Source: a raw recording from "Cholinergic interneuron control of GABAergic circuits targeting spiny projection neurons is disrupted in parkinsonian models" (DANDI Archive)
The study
The authors compare striatal circuits of control and Parkinson's-model mice, asking how cholinergic interneurons, which release acetylcholine, act on GABAergic interneurons that regulate spiny projection neurons.

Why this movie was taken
It is one of many repeated trials collected to measure electrically evoked acetylcholine release in both groups; it was not chosen for what it shows. It is a 280 µm sagittal brain slice from a male C57BL/6 Parkinson's-model mouse (keyword: dopamine depletion; mouse 2, slice 3, field 3, trial 1; no drug is indicated by the session label). Two-photon imaging (920 nm) of GRAB-ACh3.0, a membrane sensor that brightens when it binds extracellular acetylcholine. Left: fluorescence, fixed contrast. Right: dF/F against the 3 s before the pulse, from -20% (black) to +150% (white), smoothed more heavily. The scanned disc is 50 µm across; the corners and central dot are unscanned. 173 frames, about 0.05 s apart, 0 to 8.836 s. One electrical pulse is logged at 4.95 s, from a bipolar electrode outside the field. Frames are smoothed 1-2-1 over three, so timing is slightly blurred; fine flicker is photon noise. Motion and bleaching are uncorrected. No cells are labelled.

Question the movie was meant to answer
Does the acetylcholine signal change around a single electrical pulse in this parkinsonian slice and, if so, when, where, how much and for how long?

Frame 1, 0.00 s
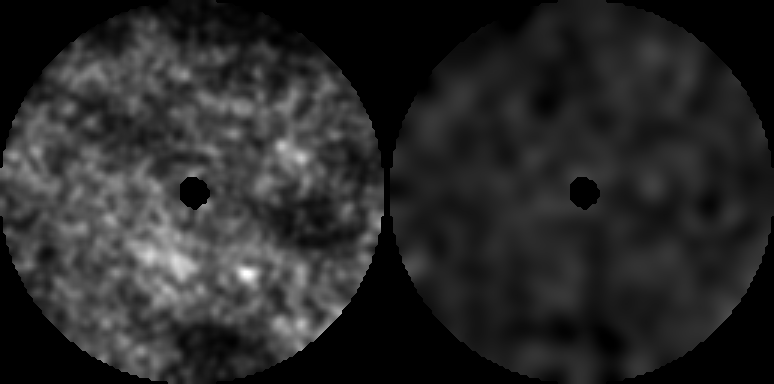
The striatal neuropil here is at rest, about five seconds before the pulse, and the sensor gives no sign of a large acetylcholine event. GRAB-ACh3.0, built on a muscarinic M3 receptor, sits in the membranes of the cells that express it and brightens when acetylcholine binds outside the cell. The mottled resting fluorescence therefore probably reflects densely packed dendrites, axons and other processes. The dim patches may be unlabelled cell bodies, vessels or myelinated fibre bundles, and the few bright spots are probably membrane-rich or strongly expressing structures rather than release sites.

The acetylcholine comes mainly from cholinergic interneurons, a small percentage of striatal neurons whose axons branch very widely. In other slice work many fire spontaneously, while acetylcholinesterase clears transmitter quickly and muscarinic autoreceptors restrain release. Dopamine normally inhibits these cells through D2 receptors, a brake that should be weakened in this dopamine-depleted tissue. The lesion also changes the cells themselves, however: in slices from 6-OHDA-lesioned mice they fire more slowly, about 1.7 against 2.6 Hz (PMC7380940). The pulse will test how much acetylcholine their axons release when driven together, and how fast it disappears.

For now dF/F lies close to zero across the disc, with faint patches that are within noise. Because dF/F is relative, steady acetylcholine tone could still be present but would be hidden in the baseline.

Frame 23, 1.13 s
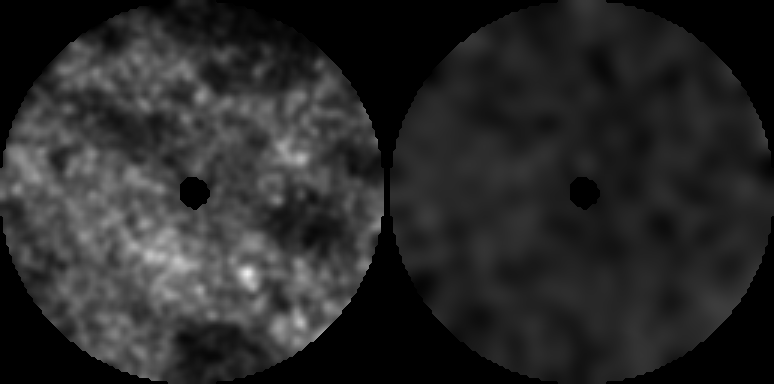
The striatal tissue stays at rest through this first second, with no acetylcholine event large enough to stand out. The faint dF/F patches move from frame to frame without growing or spreading, as photon noise would. The bright and dim structures keep their places, so they more probably reflect where sensor-bearing membrane lies than changing acetylcholine.

The dF/F reference is taken later, from about 1.95 s until the pulse. The field averages about 2-4% above that reference during this first second, so sensor fluorescence starts slightly higher than its later average. Slow bleaching is the simplest explanation, though a small fall in acetylcholine tone could look the same.

This quiet does not show that the cholinergic interneurons are silent. If some are firing, their spikes are probably too few or too poorly synchronised, and acetylcholinesterase too fast, for release to rise above the noise in this small field.

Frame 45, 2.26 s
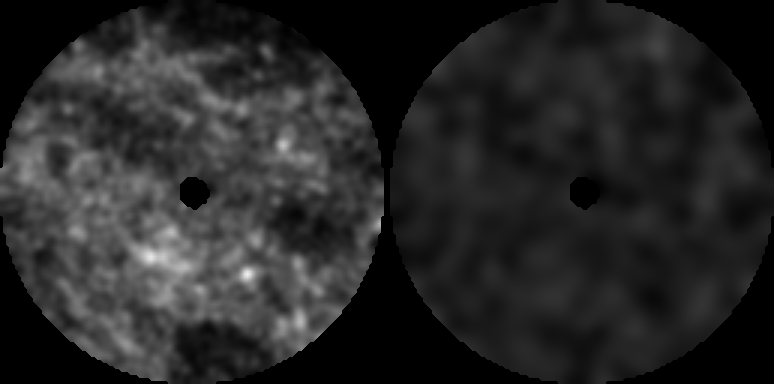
The striatal tissue did not visibly change between 1.13 and 2.26 s: acetylcholine reported by GRAB-ACh3.0 stays at its resting level, with no release event above noise. Faint dF/F patches, including some near the edge of the field, come and go between neighbouring frames without building or spreading, whereas a burst of release large enough to detect would be expected to brighten nearby membrane together and then decay over several frames.

The absence of obvious synchronised release is not surprising even with a weaker D2 brake, since dopamine-lesioned cholinergic interneurons fire more slowly, not faster, in slices without drug treatment (PMC7380940). Asynchronous firing or a raised steady tone would remain hidden here. The sensor-bearing processes and dim, probably unlabelled structures also hold their places, so the tissue is stable enough for later changes to be compared with this rest. From about 1.95 s the recording is inside the dF/F reference window, so values near zero are now partly built in and say less about slow drift than before.

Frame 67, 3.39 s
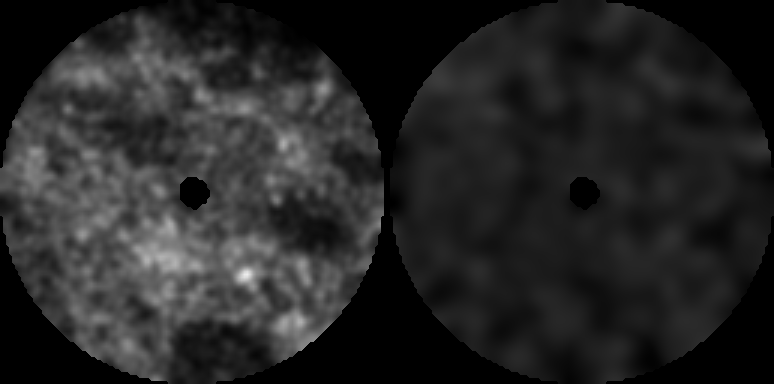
The striatal tissue did not visibly change between 2.26 and 3.39 s: GRAB-ACh3.0 still reports acetylcholine at its resting level, about a second and a half before the pulse. Faint dF/F patches appear in different places from frame to frame, and none persists, spreads or decays as a release event should. This whole interval lies inside the reference window, which fixes the average near zero but would not hide a brief, large transient, so the absence of one is informative.

The cholinergic axons here therefore produced no detectable synchronised release. If their parent interneurons are firing, each spike probably releases too little acetylcholine, at too scattered a set of sites, to rise above noise before acetylcholinesterase removes it. The pulse should therefore not meet axons just depressed by a large local burst. Whatever restraint ongoing release does impose through muscarinic autoreceptors may be weak in this tissue, because their control of calcium channels in these cells is diminished after dopamine depletion (reviewed in PMC7380940).

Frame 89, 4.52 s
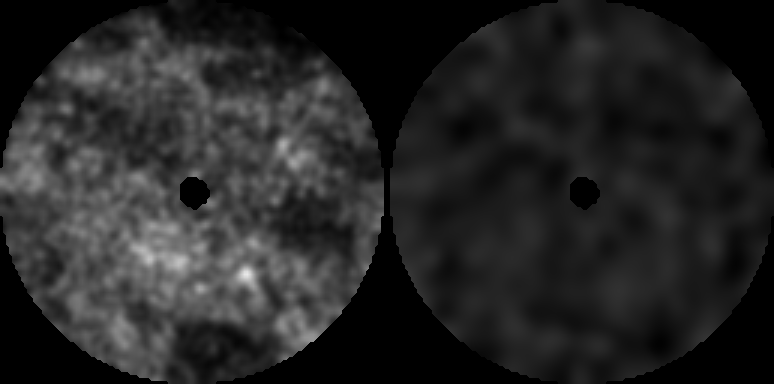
The striatal tissue did not visibly change between 3.39 and 4.52 s: GRAB-ACh3.0 still reports resting acetylcholine, with about 0.4 s left before the pulse. Small dF/F patches, including those near one edge of the field, shift place from frame to frame. Because the sensor releases acetylcholine over hundreds of milliseconds, a real, detectable release event should have lingered at one site across several frames, so these patches are better explained as noise.

In other slice work cholinergic interneurons fire at up to a few spikes per second. If the cells supplying axons here are doing so, each has probably fired several times by now, without enough synchrony to show. The sensor-bearing membranes keep their pattern, so a prompt, lasting rise after 4.95 s could reasonably be attributed to the pulse rather than to slow drift or ongoing release.

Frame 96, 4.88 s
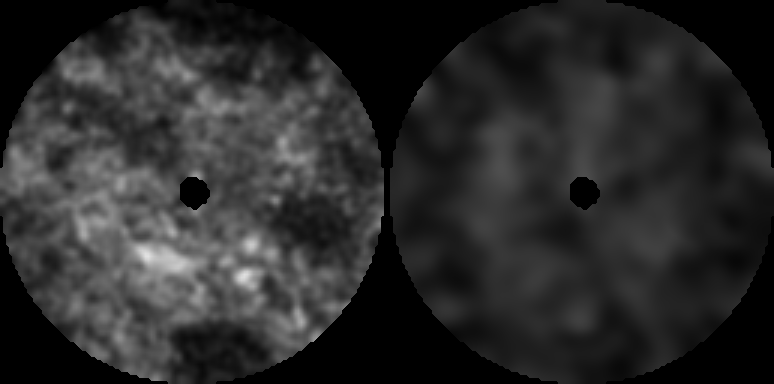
The tissue stays at rest until about 4.83 s, then GRAB-ACh3.0 begins to report more acetylcholine across the inner part of the neuropil. In the 4.88 s frame, dF/F climbs to roughly 20% in the strongest patches and averages about 10% within 13 µm of the centre, while the outer rim stays at rest; the dim structures hold their places, which argues against a large tissue shift.

This slightly precedes the logged pulse at 4.95 s, but each displayed frame includes a share of the next, whose scan probably spans the pulse. The simplest reading is therefore the leading edge of evoked release, blurred backwards in time, rather than cholinergic axons firing early. The same centre-first onset appears in this frame in five other recordings of the study, from control and model mice alike. It therefore reflects which part of the disc was scanned after the pulse, not a place where acetylcholine was released first, and a chance spontaneous event is very unlikely.

The pulse has probably recruited many axon branches together, so that release from scattered sites now adds up.

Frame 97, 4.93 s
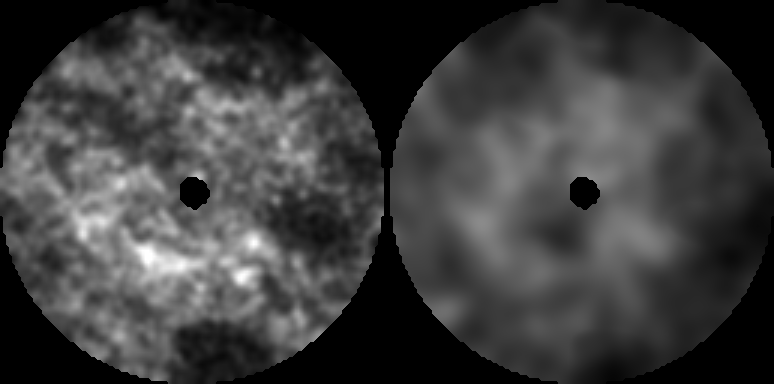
The cholinergic axons are now releasing acetylcholine through this neuropil: over one frame the field average climbs from about 4% to 26% dF/F, and the strongest patches reach roughly 60-70%. The rise builds on areas already brightening at 4.88 s and fills in between them, which makes noise very unlikely and supports the evoked-release reading. The label still falls just before 4.95 s, but temporal smoothing and scan time blur the pulse into this frame, so the true onset is probably steeper than it looks.

The pulse probably fires many axon branches directly, and calcium entry then triggers vesicle release within milliseconds. Nearly simultaneous brightening at separated places fits many local sources better than one spreading front.

The response looks strongest in the inner field, at about 45%, and weakest at the rim, at about 11%. This is not a biological gradient: recordings from other slices and mice show the same centre-to-rim order in this frame, as expected if the rim was scanned before the pulse took effect. A weak pocket near the centre is different, because its surroundings at the same radius have already risen. Sensor binding may still lag release, so this need not be the peak.

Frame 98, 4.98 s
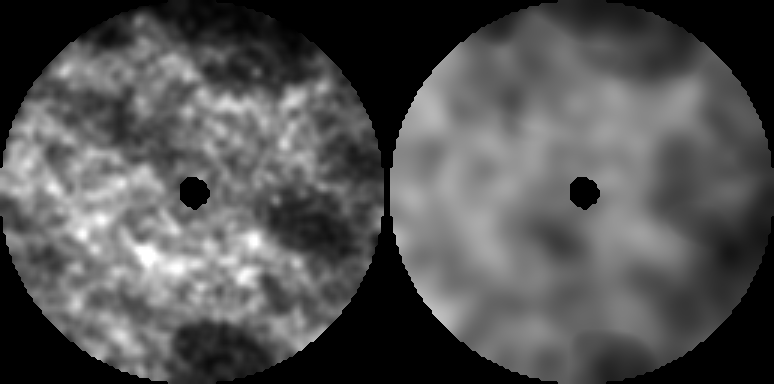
The cholinergic axons have now raised acetylcholine across nearly all of this neuropil: GRAB-ACh3.0 averages about 52% dF/F, with the middle half of the field between roughly 35 and 70%. The outer field has largely caught up with the centre, and this late filling need not mean acetylcholine is spreading, since scan timing across the disc produces the same order in other recordings. Overlapping release from many axon branches is more likely, with diffusion blending neighbouring sites. Vesicle release after one pulse is probably mostly over, so part of the continuing rise may be the sensor still binding transmitter.

Several weak areas now match dim structures, including the rounded one at the lower edge, probably a cell body or fibre bundle. There, few release sites lie inside and non-responding background dilutes dF/F; the display also damps dim areas. The weak pocket near the centre has the opposite setting: it is among the brightest tissue at rest, so a high resting signal that does not respond, perhaps internal membrane or sensor already occupied, may be diluting its dF/F.

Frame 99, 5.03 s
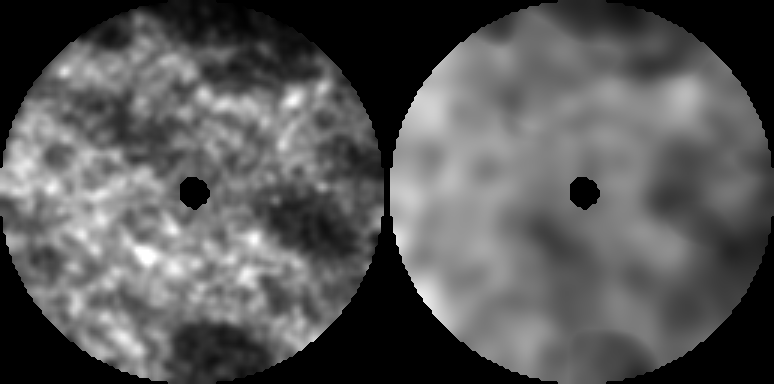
The acetylcholine response now peaks for the field as a whole, roughly 80 ms after the pulse, at an average of about 57% dF/F. Most areas lie between 40 and 70%, with nearly a third above 70%. The inner field has already slipped from about 63 to 59% while the rim is still rising, so the apparent levelling combines early- and late-scanned tissue and is not a plateau. In other slice work this sensor takes about 90-105 ms to respond (PMC9363114), so the time of the peak is probably set partly by the sensor, and acetylcholine itself may have peaked earlier.

The neuropil along one side responds most, at about 95% and up to 100-130% at its margin, against about 30% at the opposite edge, which includes dim structures. Other recordings do not share a consistent strong side, so denser active axon branches or nearness to the stimulated fibres are possible here. A small patch across the field also reaches about 95%.

The weak pocket near the centre stays at only about 30%, now more elongated. Its absolute fluorescence gain is only modestly below the field average, so its high resting signal explains much of the low dF/F; slightly weaker release could add to it.

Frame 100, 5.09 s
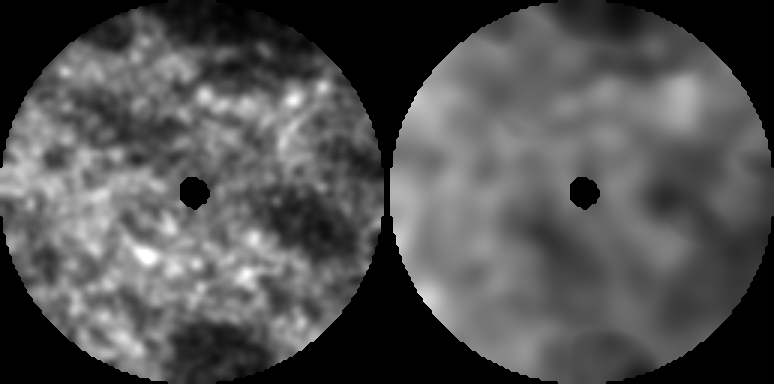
The acetylcholine response has begun to fall across the whole field, about 140 ms after the pulse. GRAB-ACh3.0 drops from an average of about 57% to 50% dF/F, with most neuropil now between 35 and 65%, and inner and outer tissue decline together. This loss over many separate places suggests that sensor unbinding now outpaces new binding, as expected if release has largely stopped and acetylcholinesterase is clearing free transmitter. The sensor probably slows the visible decline, so acetylcholine itself may have fallen earlier.

The strong margin also weakens, to around 80-90%, but remains among the brightest areas, and the small patch across the field holds near 95%. Both differ from their surroundings in the unsmoothed resting-to-peak comparison too, which favours locally stronger release or more responsive membrane over noise. The weak pocket near the centre also remains, supporting a real local difference. Bleaching is an unlikely cause, because the baseline before the pulse showed no comparably rapid loss.

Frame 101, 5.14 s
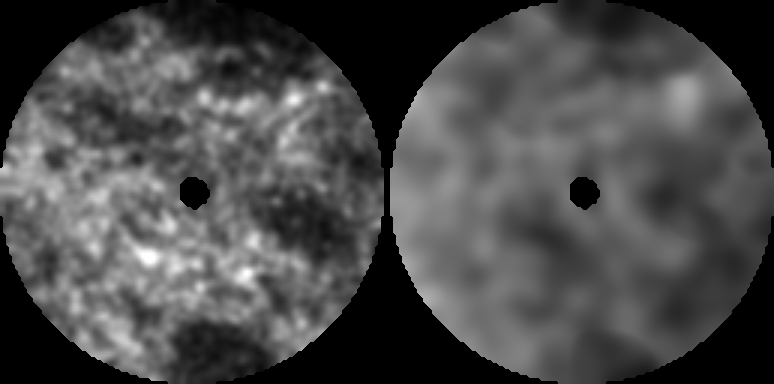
The acetylcholine response keeps falling about 190 ms after the pulse, with no sign of a second release phase. GRAB-ACh3.0 drops by roughly another 9% dF/F to an average of about 41%, so unbinding still outpaces binding. Two successive declines across many sites support a real decay, shaped by the sensor letting go of acetylcholine and by acetylcholinesterase removing it.

The strong margin falls to about 70%, in step with the rest of the field, and the neuropil on that side still stays above average. A margin that starts higher and declines in proportion fits a larger local response better than edge noise.

The small patch across the field remains strongest, near 85%. It was only ordinarily bright at rest and has become one of the brightest spots in the tissue during the response, so abundant sensor alone does not explain it. Nearby release sites, less non-responding background or a slight focus change could; sideways movement is too small to do so. The weak pocket near the centre also persists, so the uneven pattern outlasts the peak.

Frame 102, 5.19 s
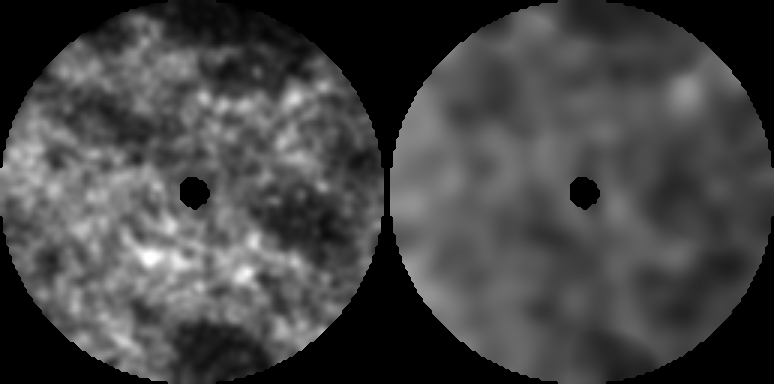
Acetylcholine signalling keeps fading about 240 ms after the pulse, and GRAB-ACh3.0 is now down to about 60% of its peak, averaging 34% dF/F. Most areas sit between 20 and 45%, while the tissue's bright and dim structures hold their places. Such a broad fall fits bound sensor emptying after release has ended. It need not be sensor unbinding alone: in other striatal slices, inhibiting acetylcholinesterase prolongs the GRAB-ACh3.0 transient without changing its single-pulse peak (PMC13449880), so clearance of free transmitter probably shapes this decay too.

The strong margin falls to about 60-65% and becomes patchier, and the small patch across the field eases to about 70-75%. Both still lead, but they are declining too, which argues against continuing local release. The weak pocket near the centre stands out less as its surroundings fall towards it, as expected if a smaller initial response is decaying alongside a larger one. New dim spots elsewhere may be noise.

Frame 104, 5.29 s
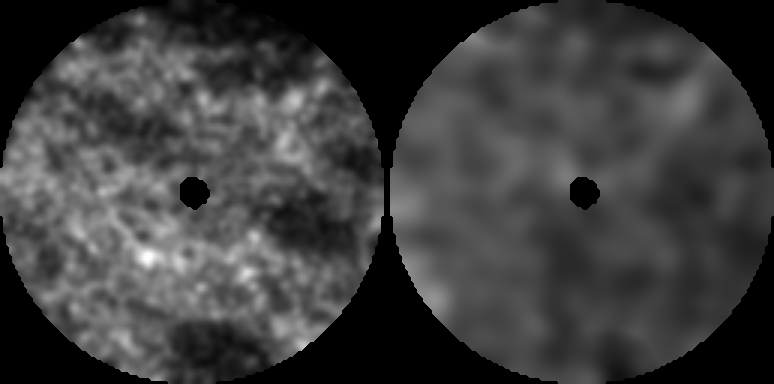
Acetylcholine signalling is still fading about 340 ms after the pulse, with no second rise. GRAB-ACh3.0 falls to an average of about 26% dF/F, just under half its peak, having crossed the halfway mark near 310 ms. The loss, roughly 8% in 100 ms, is slower than just after the peak, as expected if a shrinking pool of occupied sensor is emptying. That shape alone cannot exclude a little lingering transmitter.

The weak pocket near the centre now merges into a longer low band reaching toward the lower edge, at about 10-20%. Neuropil there may be returning to baseline sooner because its response began smaller, though noise matters more as the signal shrinks.

The strong margin has broken up, falling to about 45% and leaving one edge spot near 65-75%, and the small patch across the field has dimmed to about 50-60%. The edge spot has been part of the strong margin since the peak and is fading from over 100%, so it is better read as a large local response decaying than as renewed release.

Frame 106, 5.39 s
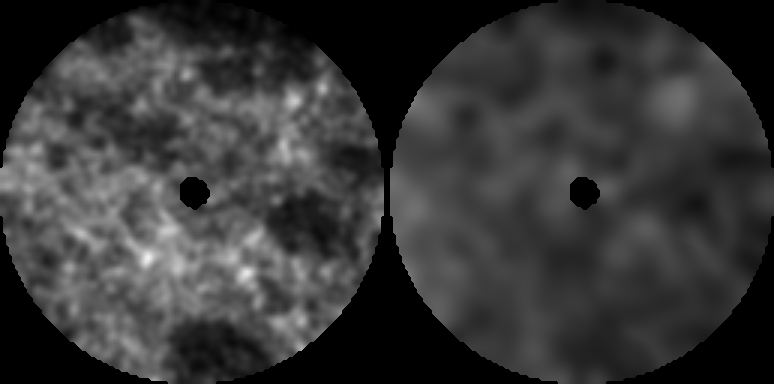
Acetylcholine signalling continues to wind down about 440 ms after the pulse, and GRAB-ACh3.0 now reports only about 10-30% dF/F through most of the neuropil, averaging 19%, a third of its peak. The further loss of roughly 5-10% over 100 ms leaves the signal above rest, so some sensor is probably still occupied or being rebound by a little residual transmitter. The low band below the centre stands out less because its surroundings have fallen towards it, as expected if weak and strong areas return to a common baseline.

The edge spot that led at 5.29 s has faded to about 45%, which argues against renewed release there. The small patch across the field barely falls, holding near 45-50%, and is now the clearest remnant. It stands well above the size of patches that noise produced before the pulse, so a larger initial response, slower local clearance or a slight focus change are likelier than noise alone. No second release phase appears.

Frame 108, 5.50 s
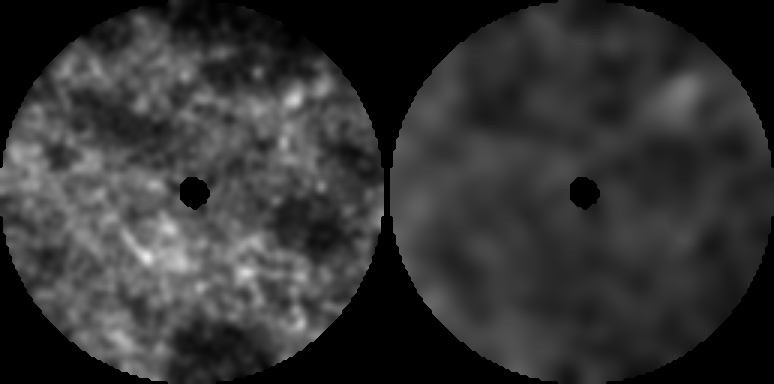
The acetylcholine response is now in its slower tail about 550 ms after the pulse. GRAB-ACh3.0 falls by a further few percent, to roughly 5-25% dF/F through most of the neuropil. Its average of about 15% is still a quarter of the peak and clearly above the pre-pulse level, so recovery is not complete. The sensor is probably still shedding its last bound acetylcholine, with rebinding of residual transmitter possible. Scattered low spots that shift between frames are more likely noise than places that have recovered first.

The small patch across the field still holds near 50%, though its outline has changed. It has now outlasted the smoothing shared by neighbouring frames and exceeds any patch in the pre-pulse rest, so random noise alone explains it poorly. Slower local clearance or stronger initial release could sustain it. The tissue has not shifted sideways by more than about 0.1 µm, so lateral movement is an unlikely cause, but a slight uncorrected change in focus could also raise dF/F at so small a spot.

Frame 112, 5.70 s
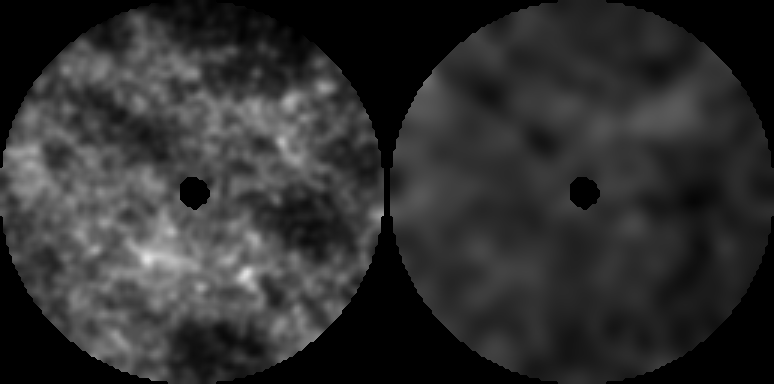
The acetylcholine response keeps sinking through its slow tail about 750 ms after the pulse. GRAB-ACh3.0 now averages about 10% dF/F, against 14-15% at 5.50 s, so the last occupied sensor is probably emptying with little free transmitter left to rebind.

The small patch across the field has finally declined, from about 50% to 25-40%. Its fall argues against sustained local release. As it fades, a separate spot nearer the centre, about 11 µm away, climbs from about 5% to 25%, against the general decline. A local late release of acetylcholine is possible, but a few micrometres of tissue rising this little could equally be noise or a slight focus change, and acetylcholine crossing from the first patch is unlikely so late.

Small dips to around or below zero appear beside two dim structures. Low baseline fluorescence makes dF/F noisier there, so these dips are not good evidence that acetylcholine tone has fallen below rest.

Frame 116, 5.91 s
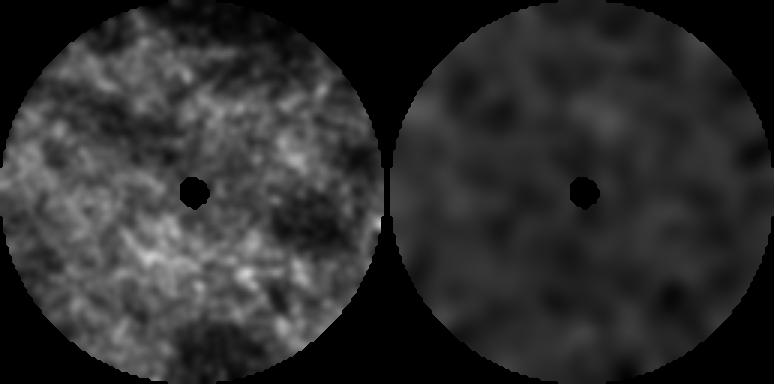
The acetylcholine response is nearly over about 960 ms after the pulse: GRAB-ACh3.0 reports roughly 0-15% dF/F through most of the neuropil, averaging about 7%, close to a tenth of the peak. Most sensor has probably released its acetylcholine, and no field-wide second wave appears.

The small patch across the field, the longest-lasting remnant, has now sunk to about the level of its surroundings, so whatever sustained it was temporary. The spot nearer the centre kept rising to about 35% at 5.81 s and has since eased to about 27%. This brief local rise is slightly larger than the rises noise produced here before the pulse, but pre-pulse rests in other recordings contain rises just as large. It could be a few axon branches releasing late, yet noise or a slight focus change is the safer reading.

One pulse has thus produced a brief signal with a fast rise and a decline lasting most of a second. Free acetylcholine was probably cleared sooner than the sensor suggests.

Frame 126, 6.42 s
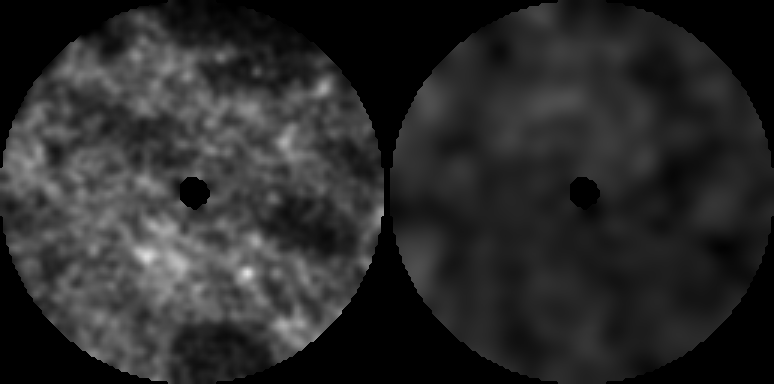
The striatal tissue is now close to rest, about 1.5 s after the pulse: patch by patch, GRAB-ACh3.0 lies within the pre-pulse flicker, but averaged over the field it still sits about 5% dF/F above the level just before the pulse, some 8% of the peak. A little sensor may therefore remain occupied, or a little acetylcholine may linger. The excess is no larger than the drift across the five seconds of rest, so it cannot be assigned firmly to acetylcholine; two other slices from this mouse had returned to baseline by about 6 s.

The spot that rose nearer the centre is gone by 6.1 s. Later faint patches, including one beside the centre at about 15-20%, reshape from frame to frame, so they are better read as noise than as new release. Dips near the dim structure to one side of the centre also shift between frames. They probably reflect low baseline fluorescence, not acetylcholine falling below its resting tone.

No detectable rebound release follows. Cholinergic interneurons may have paused or resumed firing, but asynchronous spikes were already invisible before the pulse, so this quiet cannot tell which.

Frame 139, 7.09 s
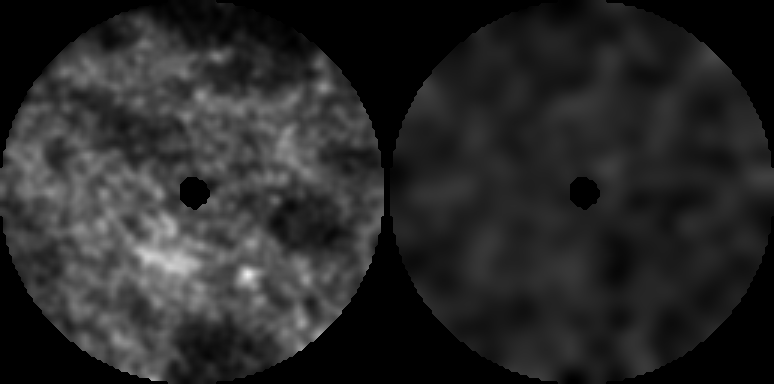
The striatal tissue has settled slightly further between 6.42 and 7.09 s: about 2.1 s after the pulse, GRAB-ACh3.0 averages some 2-3% dF/F above its level just before the pulse, down from about 5%, with single patches mostly between -5 and 10%. The faint patches above and beside the centre reshape or vanish within about 100 ms, and none brightens and then decays as evoked release did, so noise explains them best.

The field is now within the drift seen across the rest before the pulse, which suggests that the pulse left no large, lasting shift in acetylcholine tone, although a change of a few percent could be masked by bleaching or drift. Acetylcholinesterase therefore appears to have kept up with this one burst even in dopamine-depleted tissue, in line with other slice work that found cholinesterase-mediated clearance functionally unchanged after dopamine loss (PMC11578179). Whether the axons could release as much again is unknown; only a second stimulus would show that.

